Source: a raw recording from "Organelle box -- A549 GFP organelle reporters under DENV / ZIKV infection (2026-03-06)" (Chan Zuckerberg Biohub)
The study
Live A549 human lung adenocarcinoma cells, each well carrying one GFP-tagged organelle marker, were imaged in 3D on a spinning-disk confocal every 6 h, in two uninfected wells, one Dengue-virus well and one Zika-virus well.

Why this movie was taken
It is one of 8 fields of the Zika well D6 with the PEX3 marker, collected alongside Dengue (C6) and uninfected (A6, B6) fields for comparison; nobody chose it for what it shows. Left panel: GFP-tagged PEX3, marking peroxisomes, as a maximum projection that may not span the whole cell depth (gamma 0.7, fixed contrast, reduced in size; the brightest parts can saturate). Right panel: label-free phase of the same field, one plane, reconstructed from brightfield. 0.353 µm per pixel. Four frames, 0, 6, 12 and 18 h after the first; filming began a few hours after virus was added, exact delay and dose not given. No channel reports which cells are infected. Cells can move, divide or detach unseen between frames. No correction for bleaching, drift or focus was added; fields of one well may overlap and are not independent replicates.

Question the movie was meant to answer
Do the distribution and brightness of the peroxisome marker, and the look of the cells in phase, change over 18 h in a Zika-exposed well, and if so how?

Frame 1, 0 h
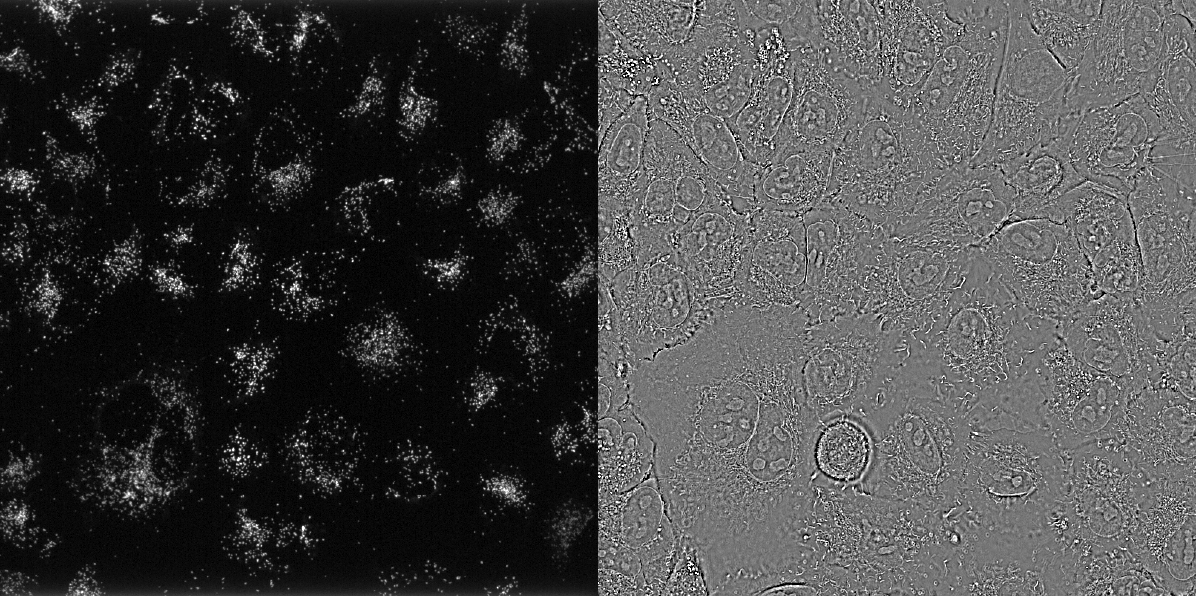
These A549 lung epithelial cells carry GFP-PEX3, a peroxisomal membrane protein that anchors PEX19 as it delivers other membrane proteins. Peroxisomes break down very-long-chain fatty acids, help make ether lipids and handle peroxide. They travel on microtubules and multiply by growth and fission. They also host MAVS, an antiviral signalling adaptor. Zika replicates on remodelled ER. In other work Zika cut peroxisome numbers by 60-70% in fetal astrocytes at 48 h [PMC6678468], and its capsid binds PEX19 but seems to lower peroxisome numbers independently of that binding [PMC8874546], so the experiment asks whether this population thins, clumps or moves.

At this first time point, already hours after virus addition, the peroxisomes are abundant and mostly separate puncta, with little diffuse PEX3 signal. Many cells gather them beside the nucleus, probably around the microtubule-organizing centre, while others spread them more loosely. The cells form a nearly confluent, flat sheet with clear nuclei and nucleoli, bordering an area with few organelles that is probably the thin lamella of a very large cell. That cell appears binucleate, and its dimmer, finer peroxisomes mass around its two nuclei, mostly to one side. One neighbour has rounded up with its peroxisomes dispersed, consistent with mitosis, although early detachment is possible. No widespread damage is evident, and neither PEX3 pattern nor cell shape identifies infected cells.

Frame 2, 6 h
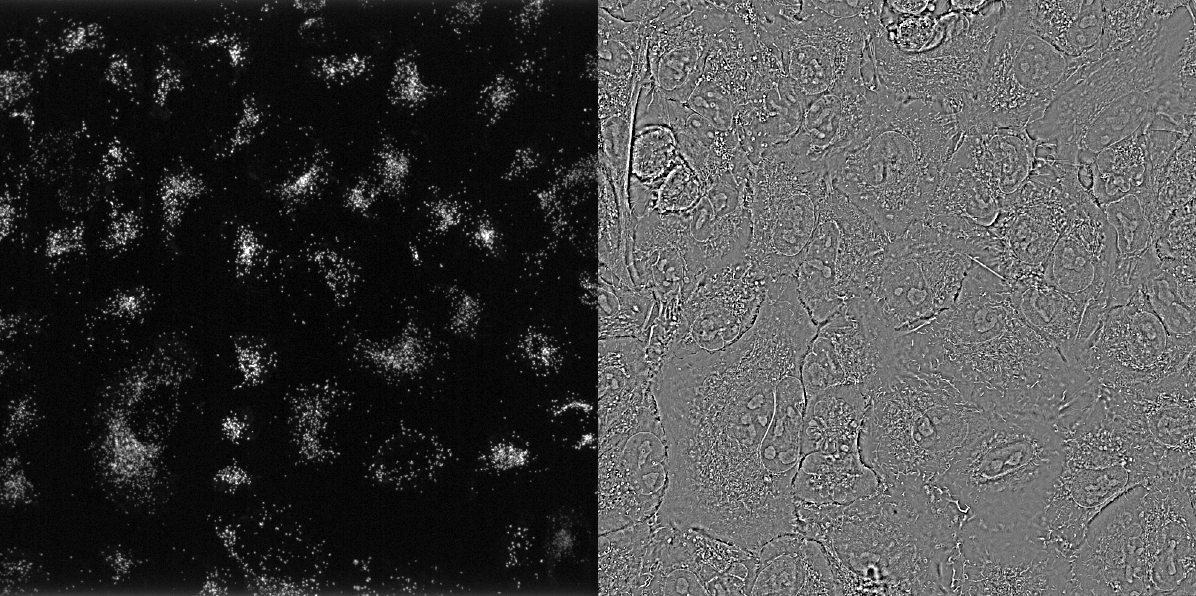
The A549 sheet is still growing and rearranging, and its peroxisome population shows no clear loss: total PEX3 signal is unchanged, although about a tenth fewer separate puncta can be resolved, as expected if some now lie closer together. The rounded cell beside the binucleate giant has been replaced by two flattened, adjoining cells, each with its own compact PEX3 cluster. This supports the mitosis reading over detachment. The dispersed peroxisomes were probably shared between the daughters and then gathered along rebuilt microtubules, although the division itself fell between frames.

The giant cell's peroxisomes now mass more tightly on one side of its nuclei, and its lamella looks narrower as neighbours close in. Elsewhere many cells keep bright juxtanuclear clusters while others remain dispersed, so any gain in clustering is modest and could reflect crowding, division or movement as easily as Zika.

New rounded cells have appeared in the upper part of the sheet, including a touching pair whose peroxisomes look sparse and dim, perhaps because they sit partly outside the imaged depth. The pair could be recent daughters or early dying cells. A small clump of dark bodies at the lower edge of the field may be a first dying-cell remnant. Widespread cytopathic damage is still absent.

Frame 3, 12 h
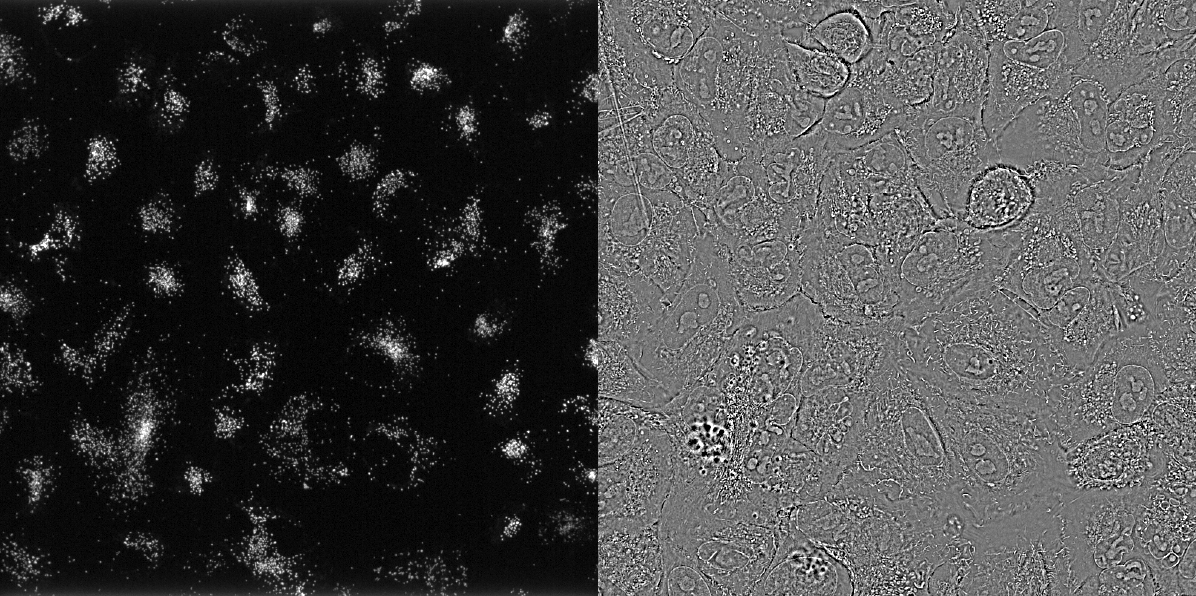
The A549 population keeps its peroxisomes through 12 h, with PEX3 puncta still abundant and total signal slightly above the start, while local signs of stress or death become plainer. The giant cell, followed by its place and its fine, dim puncta, has drawn peroxisomes into a dense streak. The peak at its focus is about 1.8 times that at 6 h, although organelles stacked in depth could contribute. The streak follows a band of aligned organelles between nuclei, so crowding neighbours may be squeezing the cytoplasm there. Small round bodies with dark centres, vacuoles or ingested debris, now lie near these nuclei. A clump of larger dark bodies overlies a separate, looser PEX3 patch, which may belong to the giant or to a neighbour. The clump is probably a dying-cell remnant, lying on the cells or engulfed, and a smaller one lies lower in the sheet. Zika has caused vacuolation in neural progenitors [PMC9555206], but crowding, phagocytosis or ordinary death could also explain this.

Rounding is still turning over. The earlier sparse pair is gone and flat cells with PEX3 clusters occupy that area, so respreading after division is plausible but untracked. A new touching pair resembles daughters, and its peroxisomes also look sparse, which fits rounded cells rising partly out of the imaged depth. Another rounded cell has a one-sided crescent of peroxisomes and could be mitotic or detaching. A granular, sharp-edged cell toward the lower right keeps a compact cluster, suggesting contraction. Most cells remain flat and intact.

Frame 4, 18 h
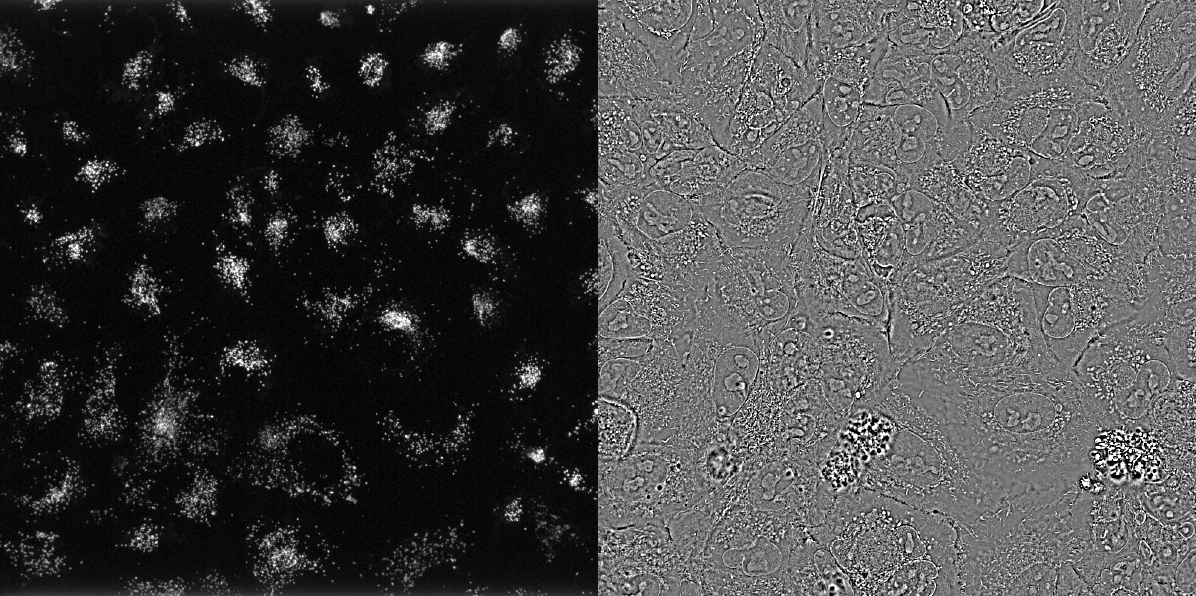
The A549 sheet still shows no general PEX3 loss at 18 h, with total signal nearly a fifth above the start, but a few cells are dying. The contracted cell toward the lower right has probably broken down into a clump of dark blebs that still carries a small, bright PEX3 focus, as in apoptosis, so its earlier compact cluster probably reflected shrinkage. A second blebbed clump, with only hazy PEX3 signal, lies below the middle of the sheet, and smaller dark bodies touch the lower edge. The remnant near the giant cell is now small, perhaps digested or displaced.

The giant cell's dense streak has loosened into a fan, and its focus is about a quarter weaker though still denser than at 6 h, so its condensation was partly reversible if this is the same cell under crowding neighbours. Other cells differ: one gathers peroxisomes into a juxtanuclear cap, another rings its nucleus. The rounded cell with the crescent is gone, and flat cells with PEX3 clusters occupy its area. Division would explain this. So would detachment followed by neighbours spreading, and a one-sided crescent is not the two-pole clustering or even dispersal described for mitotic peroxisomes in other cell lines [PMC2633614].

Over 18 h, positions change more than total signal. Resolved puncta are about 12% fewer, which tighter packing could explain as well as real loss. Without infection labelling, neither the clustering nor the scattered deaths can be assigned to Zika.

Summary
Peroxisomes multiply by growth and fission and travel on microtubules, so their arrangement follows each cell's cytoskeleton, shape and division state. At 0 h, the A549 cells form a nearly confluent sheet with abundant PEX3 puncta, gathered beside the nucleus in many cells and dispersed in others. A rounded cell beside a binucleate giant is replaced by two flat neighbours at 6 h, each with a compact cluster. This is best explained by mitosis and sharing of peroxisomes between daughters, though the division fell between frames.

The giant's peroxisomes mass to one side at 6 h, condense into a streak at 12 h and fan out at 18 h, so their packing is probably partly reversible. Small round bodies and a dark remnant appear near its nuclei at 12 h. By 18 h, two large blebbed clumps indicate scattered death, while most cells remain flat and intact. The sheet fills in, and PEX3 puncta persist throughout.

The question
The movie answers partly. Total PEX3 signal does not fall: it is about 18% higher at 18 h than at 0 h. Resolved puncta drop about 12%, so modest loss cannot be separated from tighter packing or cells lying outside the projection. Nothing here resembles the 60-70% loss reported in Zika-infected astrocytes at 48 h [PMC6678468], but this movie ends earlier and in another cell type. Distribution changes within individual cells, most clearly in the giant, with only a modest overall shift toward compact clusters. In phase, the lamellar area narrows, rounded cells come and go, a small dark clump appears at the field edge at 6 h, and clear remnants and dying cells follow at 12 and 18 h.

Three uninfected fields also gain total PEX3 signal over 18 h (about 40-100%), but they start with open gaps that fill with cells. Juxtanuclear clusters, rings and dispersed patterns occur there too. Two further Zika fields gain 16-29% with nearly constant puncta. Large blebbed clumps like these were seen at 12-18 h in none of the three uninfected fields. One of the two other Zika fields also had rounded and blebbed cells. That hints at extra death in the Zika well, but its fields are more crowded, come from one well and carry no infection marker, so the cause stays open.

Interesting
1. The giant cell's peroxisomes condense and then loosen, with its focus about 1.8 times denser at 12 h than at 6 h and about a quarter weaker at 18 h. Microtubule motors, squeezing by crowding neighbours or nearby engulfment could do this. In other work Zika replication vesicles and ER gather at the organizing centre of infected A549 cells [PMC13288479]; whether peroxisomes follow is a guess. The change is clear but its cause is uncertain. Imaging every few minutes with microtubule, lysosome and viral-protein markers would separate these.

2. One dying clump at 18 h carries a bright PEX3 focus, while another has only hazy signal. Peroxisomes may outlast cell breakdown for different times, though a neighbour's peroxisomes or autofluorescence could contribute. Confidence is low to moderate. Frequent 3D imaging with annexin V, a caspase reporter and an untagged control would test it.

3. Some cells hold dense, fine puncta and others sparse, coarser ones, at every time point. Uninfected fields show the same variation, so infection is not needed to produce it; different fission rates or tagged-PEX3 levels are likelier. Per-cell 3D counts, endogenous PEX14 and viral-antigen staining, and DRP1 inhibition could distinguish them.

